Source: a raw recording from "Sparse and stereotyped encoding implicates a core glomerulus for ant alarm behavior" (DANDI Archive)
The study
The authors image odour-evoked calcium signals in the antennal lobe, the first smell centre of the brain, of living clonal raider ants (Ooceraea biroi). They ask how alarm pheromones are represented across glomeruli and how alike this is between individuals.

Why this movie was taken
It is one of many recordings in which ants received an alarm pheromone, a general odorant or paraffin oil. This is a paraffin oil negative control from the general odorant experiment: right antennal lobe of a 55-day-old worker (ie1-DsRed, ObirOrco-QF2, 15xQUAS-GCaMP6s). GCaMP6s in olfactory sensory neuron axons brightens as calcium rises. Paraffin oil is given from 2.3 to 7.3 s. There are 40 volumes, about 1.2 s apart, from 0 to 47.18 s. Left: fluorescence, with dim planes brightened. Right: rise over the first two volumes, black 0% or less to white +150%; falls are not shown. Both are maximum projections of 8 of 33 planes (35-140 µm deep, 15 µm apart), so depths overlap. Sideways shifts were corrected, but not bleaching; movement or depth drift can cause speckle, patches or bright edges on the right. Pixels 0.385 µm; up is lateral and right anterior, though the picture may be rotated or mirrored.

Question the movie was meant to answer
Does fluorescence in the antennal lobe change during or after paraffin oil alone, and if so, where and when?

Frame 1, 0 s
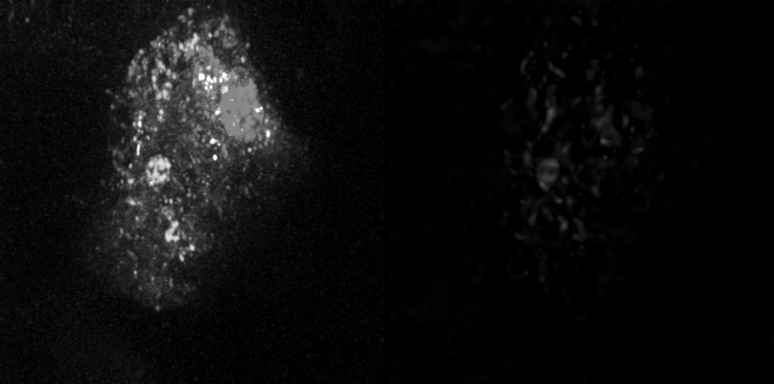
The antennal lobe is at rest, before any stimulus: this is the ant's first smell centre, where olfactory sensory neuron axons from the antenna end in compact knots of synapses called glomeruli. In insects generally, neurons carrying the same odorant receptor converge on the same glomerulus, and clonal raider ants have roughly 500 (PMC11265976). Orco, the co-receptor shared by odorant receptors, marks the neurons carrying GCaMP6s here. When an odour makes them fire, calcium enters their terminals, drives transmitter release onto projection and local neurons, and brightens the sensor.

Resting GCaMP6s already outlines the lobe, with a rounded, glomerulus-like knot in its middle, smaller bright puncta, and a broad bright region at the anterior edge, probably densely packed axons or terminals. That region's flat fill is clipped at a brightness ceiling, so it could hide calcium rises and does not prove even packing. Resting brightness reflects sensor amount as well as calcium, so it does not rank structures by activity.

The rise map is nearly dark. The rounded knot is about 20% above a baseline that includes this very volume, so it was clearly brighter now than 1.2 s later, probably through a small depth shift, although spontaneous firing could contribute. Paraffin oil, the odour solvent, will test whether the carrier and its delivery alone excite these axons.

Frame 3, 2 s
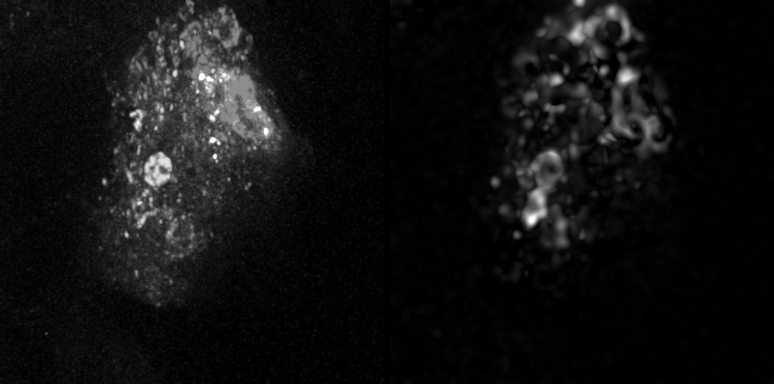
The lobe has probably shifted in depth, moving different glomeruli and axons into the sampled planes, rather than begun a smell response. The rounded glomerulus dimmed to a faint patch in the intervening volume and is back now, fuller than at the start. The next knot has opened into a dim ring, a bright chain of puncta has appeared between the two, rings along the lobe's edge have broken up, and the dense region has lost part of its even fill. Axon terminals cannot rearrange in about a second, and calcium alone would change their brightness in place. Movement also suits the rise map: bright rims and curved edges scattered across the lobe, strongest in the chain beside the rounded glomerulus. Such motion commonly comes from muscle or haemolymph pulsation, though the cause is not visible.

This volume falls at about paraffin oil onset, leaving little time for a receptor-driven response. A small local calcium rise could still be hidden here; one that stayed in a glomerulus with steady shape would be better evidence. The rounded glomerulus's faint rise at the start also fits such a shift, because the baseline included a volume nearly without it.

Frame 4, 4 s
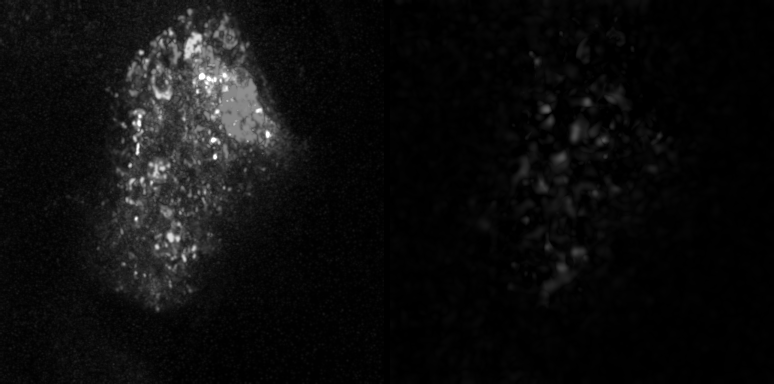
The olfactory axons show no clear response to paraffin oil, although delivery began a little over a second ago. The lobe has probably slid back toward its earlier depth. The rounded glomerulus has dimmed to a partial disc, the chain beside it is gone, ring-like knots have come back into view across the lobe from the dense axon region, and that region has regained its fill. So many structures swapping at once, in both directions within a few seconds, strengthens the case for movement over changing calcium.

The rise map supports this: the strong rims and patches of 2 s have collapsed to faint, scattered flecks, none filling a recognisable glomerulus. The rounded glomerulus's dimming leaves no trace there because falls are not shown, and it need not mean its neurons fell silent. A weak response could hide beneath the flecks or still be coming, since vapour must reach the antenna and GCaMP6s brightens over hundreds of milliseconds. The remaining seconds of stimulus are a fairer test.

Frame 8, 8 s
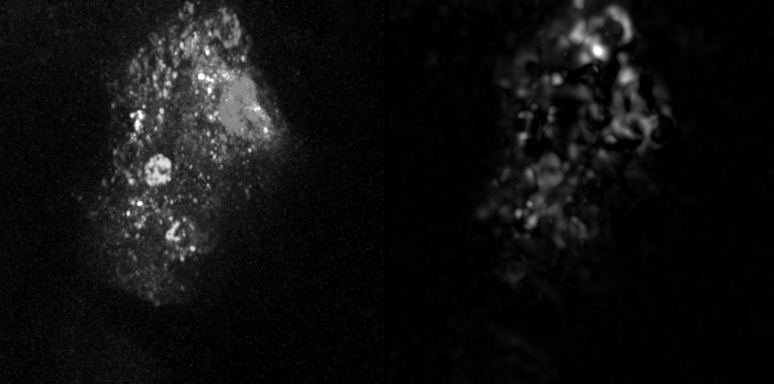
The olfactory axons stay close to rest through the remaining seconds of paraffin oil, then the lobe probably shifts in depth again just after delivery ends. During the oil, ring-like knots and the dense axon region keep their form, and the rise map shows only faint flecks. The rounded glomerulus strengthens and fades without a sustained rise.

By 8 s that glomerulus is full, but other knots have changed shape: several rings near the lobe's edge break into small puncta, another ring fills out, and the dense region loses even fill. Rises trace rims and branching edges, brightest beside that filling ring at the lobe's narrow end, and the chain of puncta beside the rounded glomerulus rises again, less than at 2 s. Such widespread remodelling suggests movement, although the glomerulus's disc-like rise could include calcium. The disc is no brighter than at 2 s, when the oil had barely started.

The timing alone would suit an odour: in another recording of this ant, one glomerulus began responding to isopropanol at about 6 s and peaked near 8 s. Both shifts also fall near a switch in delivery, so the ant may have moved in response to it, but two coincidences are weak evidence.

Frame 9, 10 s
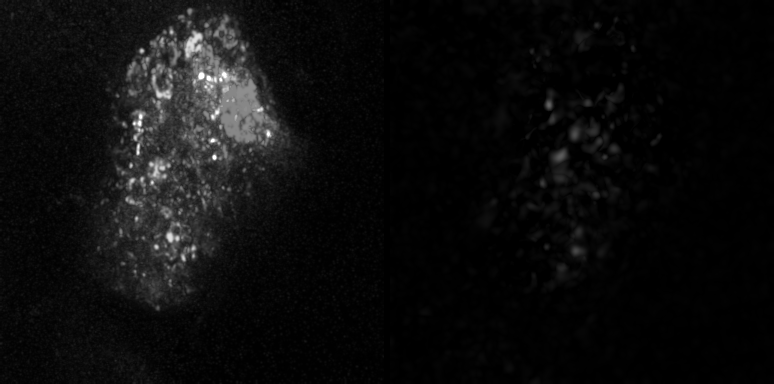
The olfactory axons show no lasting response about 2.4 s after paraffin oil ends, and the lobe has probably slid back toward its earlier depth. The rounded glomerulus has dropped from a full disc to a few puncta, while ring-like knots near the lobe's edge have re-formed and the dense axon region has regained its even fill. The ring that filled out at 8 s has lost that form.

The strong rims and branching edges have gone from the rise map, leaving faint flecks and a small patch beside the rounded glomerulus's place. This repeats the 2 to 4 s reversal, so the 8 s pattern was most likely a brief displacement rather than an off-response. GCaMP6s can lose much of a small signal in 2 s, so fading alone would not exclude calcium; the reversal of shape is the stronger evidence. The abruptness also argues against an odour response: when this ant was given isopropanol in another recording, the responding glomerulus kept most of its rise at this time. A weak rise in the rounded glomerulus at 8 s remains untestable, because it has mostly left the sampled planes.

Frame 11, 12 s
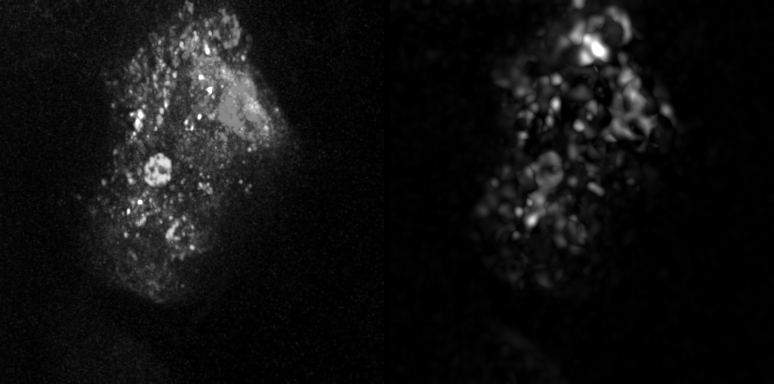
The lobe has probably shifted in depth a third time, nearly 5 s after paraffin oil ended, rather than its olfactory axons starting a delayed response. The shift begins gently: the rounded glomerulus partly refills while the edge rings and dense axon region keep their form. Within the next volume that glomerulus becomes a full, mottled disc, the rings break into puncta, and the dense region loses its even fill and spreads along the lobe margin.

Rises appear across much of the lobe, strongest in a compact cluster at its narrow end, next in the chain of puncta beside the rounded glomerulus, and patchy over the dense region. The same places rose at 8 s, which favours a return to a similar depth. The rounded glomerulus shows a moderate rise, but its baseline averages one volume with it and one nearly without, so its return alone could produce that. A small calcium rise there, or in the cluster, cannot be excluded.

This shift matches no switch in delivery, which weakens the suggestion that the ant moved in response to the stimulus and favours spontaneous movement.

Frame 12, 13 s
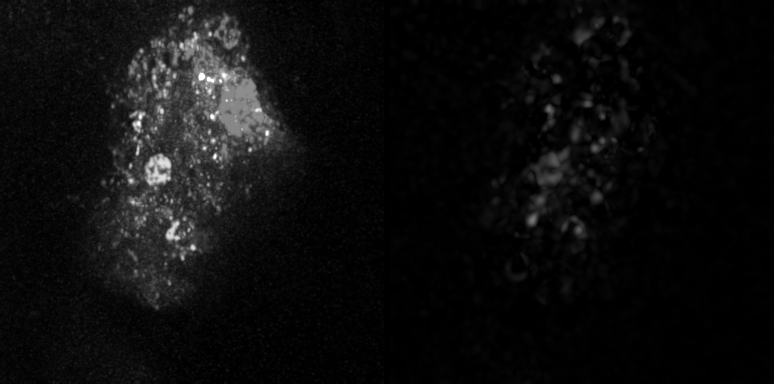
The lobe has probably slid part of the way back toward its earlier depth, with no spreading odour response in its olfactory axons about 6 s after paraffin oil ended. The dense axon region has regained its compact fill, and some ring-like knots are re-forming along the lobe's edge. The strong rise in the narrow-end cluster has nearly gone within one volume. GCaMP6s can fade substantially in that time, but losing the rise as neighbouring structures regain their form favours movement.

Unlike the 10 s return, this one leaves the rounded glomerulus a full, mottled disc, while the knot beyond it remains a compact group of bright puncta. The disc's modest rise has persisted in place for two volumes, the pattern I said would better support calcium. However, its baseline still includes a volume where it was nearly absent, and the chain beside it remains moderately raised too, so incomplete return is the simpler explanation. A weak spontaneous calcium rise remains possible.

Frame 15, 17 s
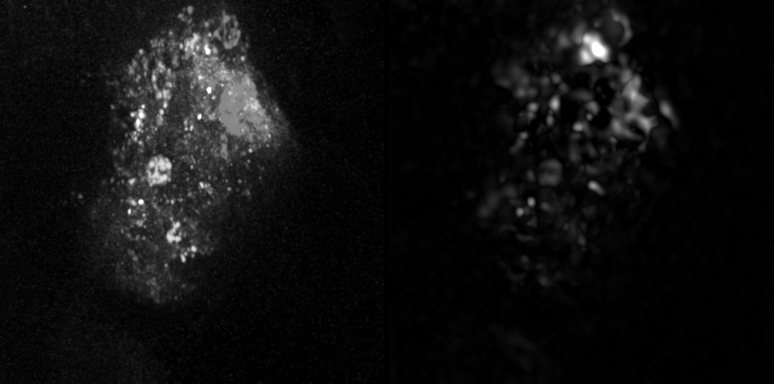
The lobe most likely finishes its return, then shifts in depth a fourth time about 10 s after paraffin oil ended, with no sign that its olfactory axons have begun a delayed response. Over the first two volumes the rounded glomerulus shrinks from a full disc to a few puncta, while the edge rings sharpen and rises stay faint. This supports incomplete return as the explanation for its lingering rise at 13 s.

Within the next volume that glomerulus is a full disc again, edge rings begin to loosen, and the dense axon region spreads along the margin. The narrow-end cluster rises strongly, reaching the map's ceiling, and patches run over the dense region, much as at 12 s. The chain beside the rounded glomerulus rises little this time, so the level reached is not quite the same. The cluster's repeated brightening alongside these changes of shape favours displacement, although spontaneous calcium could contribute.

Shifts now recur at uneven intervals of about 4 to 6 s, before and well after delivery ends, suggesting spontaneous movement, such as muscle contraction or haemolymph pumping.

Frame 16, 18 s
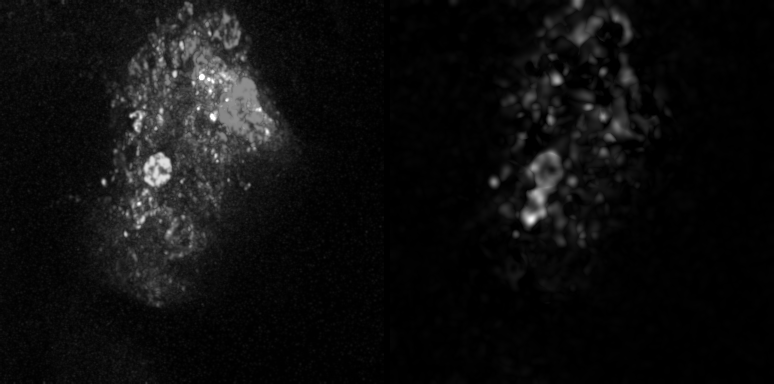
The lobe probably keeps moving in depth about 11 s after paraffin oil ended, carrying different parts of its axon terminals into the sampled planes, with no lobe-wide response. The strong rise in the narrow-end cluster has collapsed within one volume. As at 13 s, the rounded glomerulus stays full, but here the dense axon region has not regained its even fill, the edge rings are fully broken up, and the next knot has turned from bright puncta into a dim ring. The lobe has therefore not simply slid back.

The rounded glomerulus is brighter and more complete than at 17 s, and its rise has grown, strongest around its rim. This second volume of increase in place could suit a calcium signal. However, the chain of puncta beside it, absent at 17 s, has returned and rises even more, and the full combination of rim-raised disc, chain and open knot matches the 2 s volume, at about oil onset. A return to that depth is therefore much the simpler explanation. Spontaneous firing could contribute; a response to oil this late is unlikely.

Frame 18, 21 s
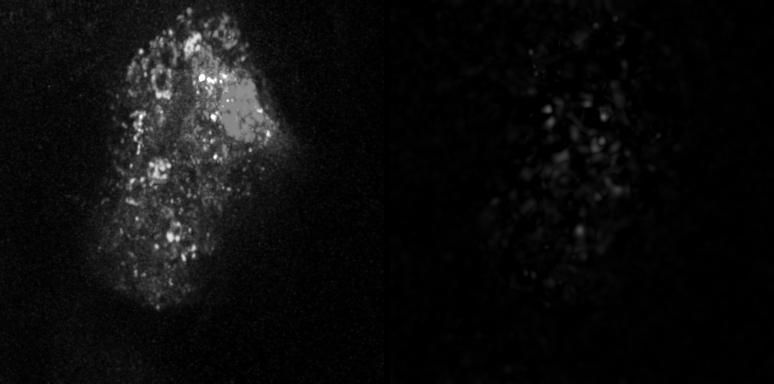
The lobe probably slides back toward its earlier depth in two steps, ending at 21 s with its olfactory axons near baseline, more than 13 s after paraffin oil ended. In the first volume, the rounded glomerulus stays a full disc while its rise weakens, along with the chain of puncta beside it, and the next knot regains bright puncta. In the second, that disc breaks into a partial cluster, ring-like knots re-form along the lobe's edge, and the dense axon region regains its even fill. Only faint, scattered flecks remain in the rise map.

Fading inside an intact disc could be a calcium transient decaying, since GCaMP6s falls over a second or two. However, the neighbouring chain faded with it, and the disc then lost its shape as the rings returned, which weakens the case for calcium made at 18 s. A small spontaneous contribution remains possible, but nothing here points to a lasting response to oil.

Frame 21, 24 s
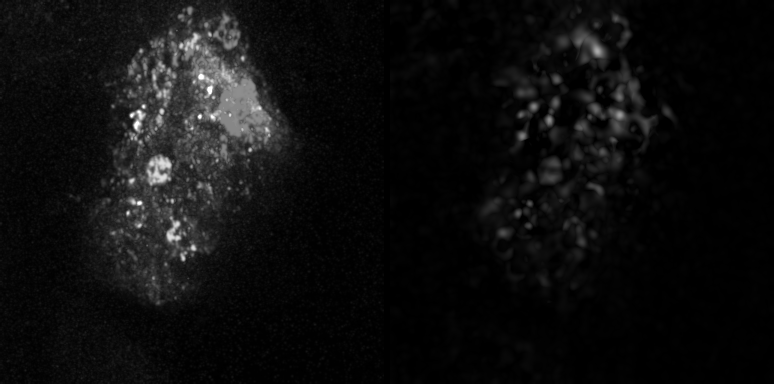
The lobe rests for about two volumes, then probably shifts in depth a fifth time, nearly 17 s after paraffin oil ended. While the edge rings, partial rounded glomerulus and dense axon region hold their form, the olfactory axons stay near baseline with only small flecks. These still volumes are a fair test, and they show no lasting effect of oil.

The shift starts gently at 23 s, as the rises strengthen slightly and a ringed knot at the narrow end sharpens. By 24 s the rounded glomerulus is a full disc, edge rings have loosened into puncta, and the dense region has changed outline along the margin. The narrow-end cluster rises again, more weakly than at 17 s, alongside branching edges, while the chain beside the rounded glomerulus stays low, as it did then. The disc's fairly even rise could include calcium, but its return into view suffices.

Shift onsets are 4 to 7 s apart, so the movement is recurrent but not strictly rhythmic.

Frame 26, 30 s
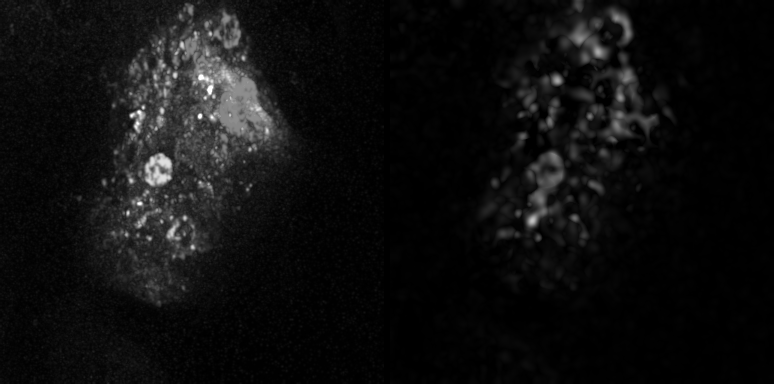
The lobe probably moves in depth more often now, shifting at 27 s and 30 s with returns between, while its olfactory axons show no response outlasting these displacements, up to 23 s after paraffin oil ended. At 25 s the narrow-end cluster's rise collapses; it returns to the map's ceiling at 27 s, then collapses again by 28 s. The rounded glomerulus keeps its disc with a moderate rise until 29 s, when it becomes partial, edge rings re-form and the map nearly clears.

At 30 s that glomerulus is full and bright, raised mainly around its rim, with a strongly raised chain of puncta beside it and the next knot partly opened into a ring. This combination resembles 2 s and 18 s, suggesting repeated excursions to similar depths and further weakening the case for calcium in them. Co-active neighbouring glomeruli remain possible.

Shift onsets have shortened to about 2 to 4 s, and sampling every 1.2 s could disguise a faster movement.

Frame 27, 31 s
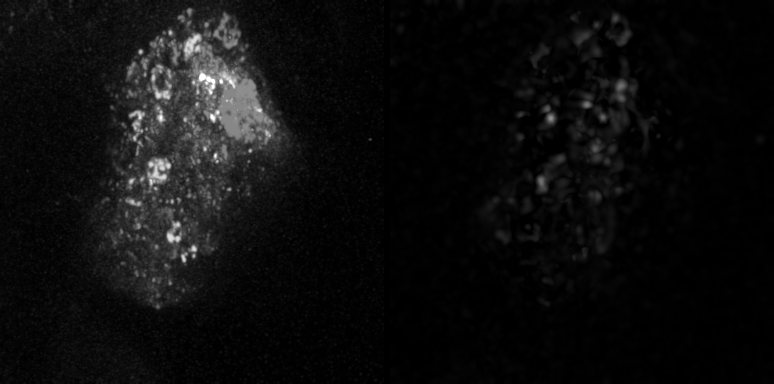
The lobe probably slides back toward its earlier depth within one volume, leaving its olfactory axons near baseline about 24 s after paraffin oil ended. The rounded glomerulus breaks from a full disc into a partial cluster, a ring-like knot re-forms along the lobe's edge, and the next knot closes from an open ring into a compact group of bright puncta. The raised rim and the neighbouring chain fade together, leaving a small raised patch beside the glomerulus and scattered flecks across the lobe.

GCaMP6s could lose much of a signal in this time, so the fading alone does not exclude calcium. The simultaneous change of shape in separate glomeruli is harder to explain that way, and it supports reading the 30 s rises mainly as displacement. The remaining flecks fill no recognisable glomerulus, so they probably reflect incomplete realignment, though weak spontaneous firing could hide among them.

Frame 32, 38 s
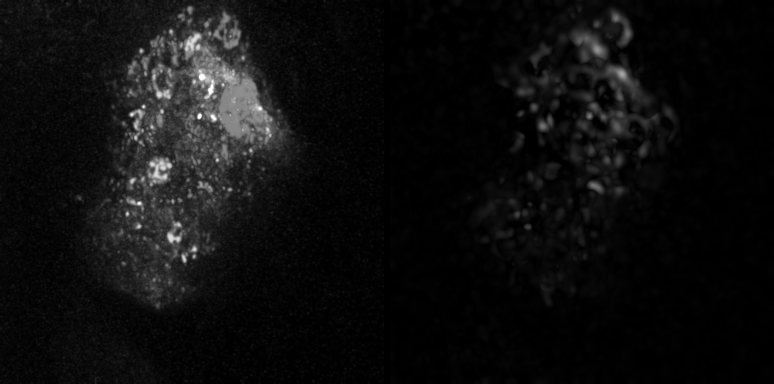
The lobe probably makes a moderate excursion at 34 s and begins another at 38 s, with its olfactory axons near baseline between them and no response to oil up to 30 s after delivery ended. At 34 s the rounded glomerulus fills from a partial cluster into a disc, with a modest, fairly even rise, while curved edges rise around the dense axon region. By 35 s the disc is partial again and the edges have faded. At 38 s similar edges return, strongest toward the narrow end, but the glomerulus stays partial and barely raised.

Edge rings and the dense region largely keep their form, and the chain beside the rounded glomerulus stays low. The 34 s pattern closely repeats that at 24 s, so the lobe probably reached much the same level then, short of the larger displacement at 30 s. The disc's rise at 34 s could include spontaneous calcium, but its change of shape, the edges alongside it and the repeat favour displacement.

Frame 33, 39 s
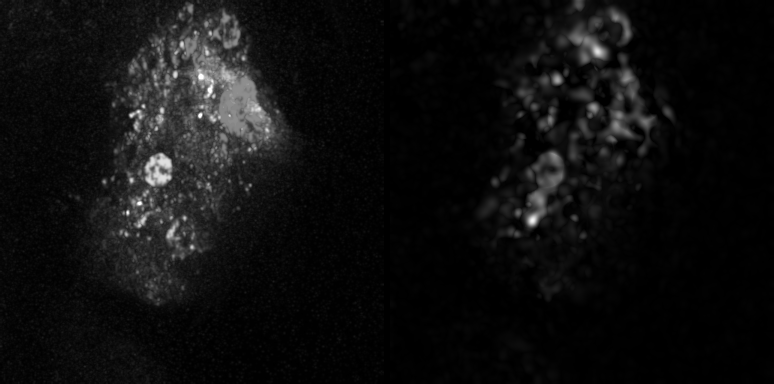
The lobe probably slides further in depth, carrying its olfactory axon terminals close to the level of 18 s and 30 s, rather than producing a response about 31 s after paraffin oil ended. The rounded glomerulus fills from a partial cluster into a disc, raised mostly around its rim. A chain of puncta appears beside it and rises more strongly, while the next knot opens from compact puncta into a dim ring. Edge rings break up at the same time, the narrow-end cluster rises, and branching rises spread around the dense axon region.

Having appeared at 2, 18 and 30 s as well, this combination favours a repeated displacement, begun gently in the previous volume. Neighbouring glomeruli firing together could brighten the disc and chain, but would not readily open the next knot or break up distant rings. A small spontaneous calcium rise could still be mixed in.

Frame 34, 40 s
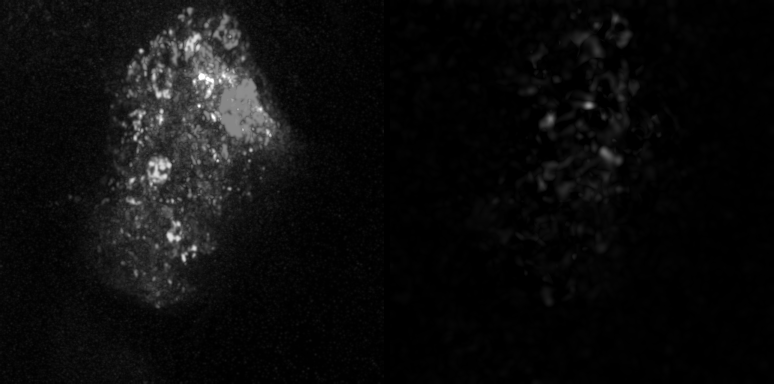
The lobe probably slides back toward its earlier depth within one volume, leaving its olfactory axons near baseline about 33 s after paraffin oil ended. The rounded glomerulus loses part of its disc and becomes a gapped cluster, the chain of puncta beside it disappears, and the next knot closes from a dim ring into compact bright puncta. Ring-like knots re-form along the lobe's edge, and the raised rim, chain and branching patches all fade together.

This repeats the return at 31 s, supporting a displacement between similar depths over calcium firing in the disc and chain. GCaMP6s decay could dim them, but would not restore distant rings.

A few small raised spots remain, two close to spots already raised at 39 s. The main ones were also raised at 36 s, when the lobe lay at a similar depth. None fills a recognisable glomerulus, so a small standing offset from the baseline depth is likely, though weak spontaneous calcium is possible. Uncorrected bleaching could also mask a slow, small rise, so this return to baseline argues mainly against a large lasting response.

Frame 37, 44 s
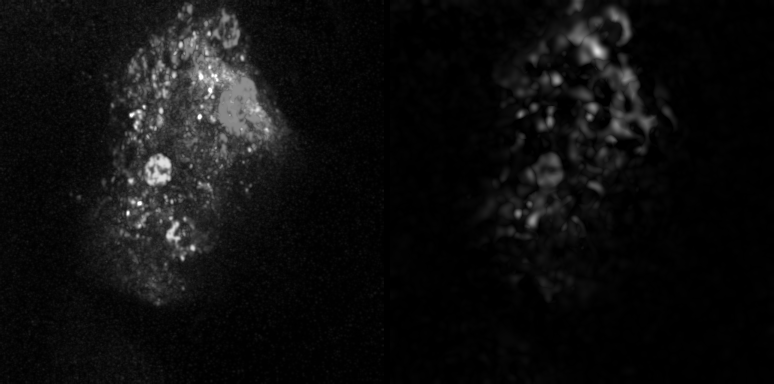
The lobe holds nearly still for one more volume, then probably shifts in depth over the next two, with no sign that its olfactory axons are responding to oil about 36 s after delivery ended. At 41 s the partial rounded glomerulus, edge rings and next knot keep their form. One small spot between the rounded glomerulus and the edge rings strengthens in place to its highest level so far. It has brightened and faded repeatedly since before the oil, and been brighter overall since about 25 s, so it could mark spontaneous firing in a few axons, but not an effect of oil, and small depth changes could also make it flicker. It fills no recognisable glomerulus.

By 42 s that spot has faded among several others, and faint rises spread across the lobe. At 44 s they are stronger: the rounded glomerulus is a full disc, edge rings have broken up, and the next knot has partly opened. The narrow-end cluster and the chain beside the disc now rise together, as at 8, 12 and 39 s. The disc's fairly even rise could include calcium, but its filling out makes displacement sufficient.

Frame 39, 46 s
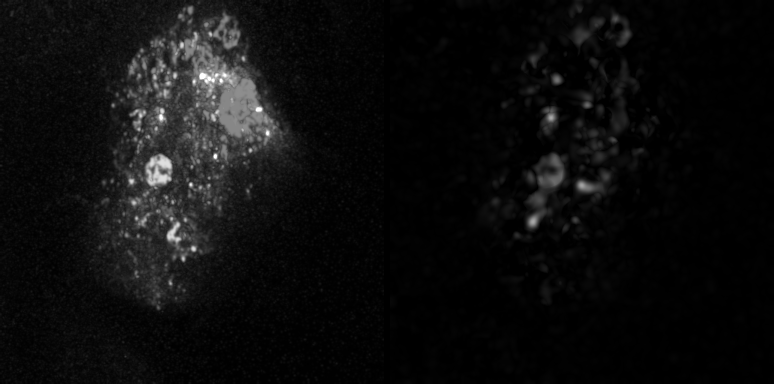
The lobe probably reaches the peak of this shift at 45 s, then slides part of the way back, with no response of its olfactory axons to oil evident nearly 39 s after delivery ended. At 45 s the narrow-end cluster and the chain beside the rounded glomerulus rise strongly together, much as at 12 and 39 s, while the dense axon region changes outline and the next knot opens. By 46 s that region has regained its fill, the knot has closed into bright puncta, and the cluster's rise has collapsed. The rounded glomerulus stays a full disc with a similar moderate rise, as at 13 s, so incomplete return again suffices.

A few axon terminals beside that glomerulus, about 4 to 7 µm across, brighten abruptly at 46 s, by roughly 75%. This is not the curved patch that rises nearby with many shifts, including 44 and 45 s; it lies about 5 µm away and was never raised before, even when the lobe rested at very similar levels at 13, 19 and 28 s. A spontaneous burst of firing in a few axons is therefore plausible, although a local displacement is possible and the spot fills no clear glomerulus.

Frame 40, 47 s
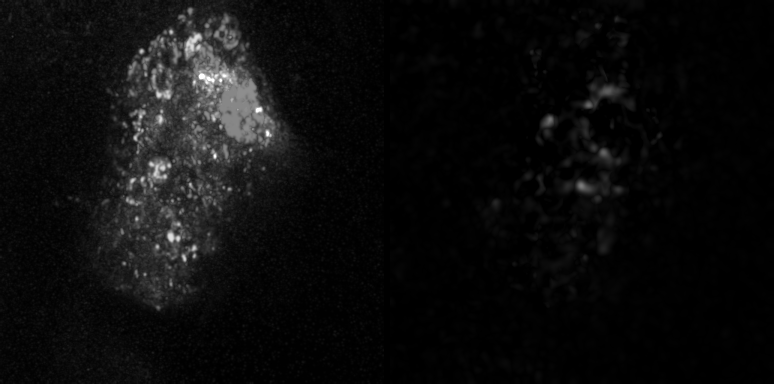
The lobe probably completes its return, leaving most of its olfactory axons near baseline as recording ends, about 40 s after paraffin oil stopped. The rounded glomerulus breaks from a full disc into a partial cluster, its rise disappears along with the chain beside it, and ring-like knots re-form along the lobe's edge. This supports incomplete return as the reason for the disc's rise at 46 s.

The few terminals that lit up beside that glomerulus at 46 s stay raised in the same place, by roughly 58% instead of 75%, while the lobe around them changes depth. An abrupt start followed by partial decay suits GCaMP6s reporting spontaneous firing, and this is the best candidate for calcium in the recording, though two volumes cannot prove it. A new faint rise borders the dense axon region, without filling a clear glomerulus.

Overall, paraffin oil evoked no evident lasting or lobe-wide response during or after delivery. The recurrent rises fit movement better. At 8 s, the shift closest to oil offset, the rounded glomerulus was no brighter than in later shifts, but a weak or brief response cannot be excluded.

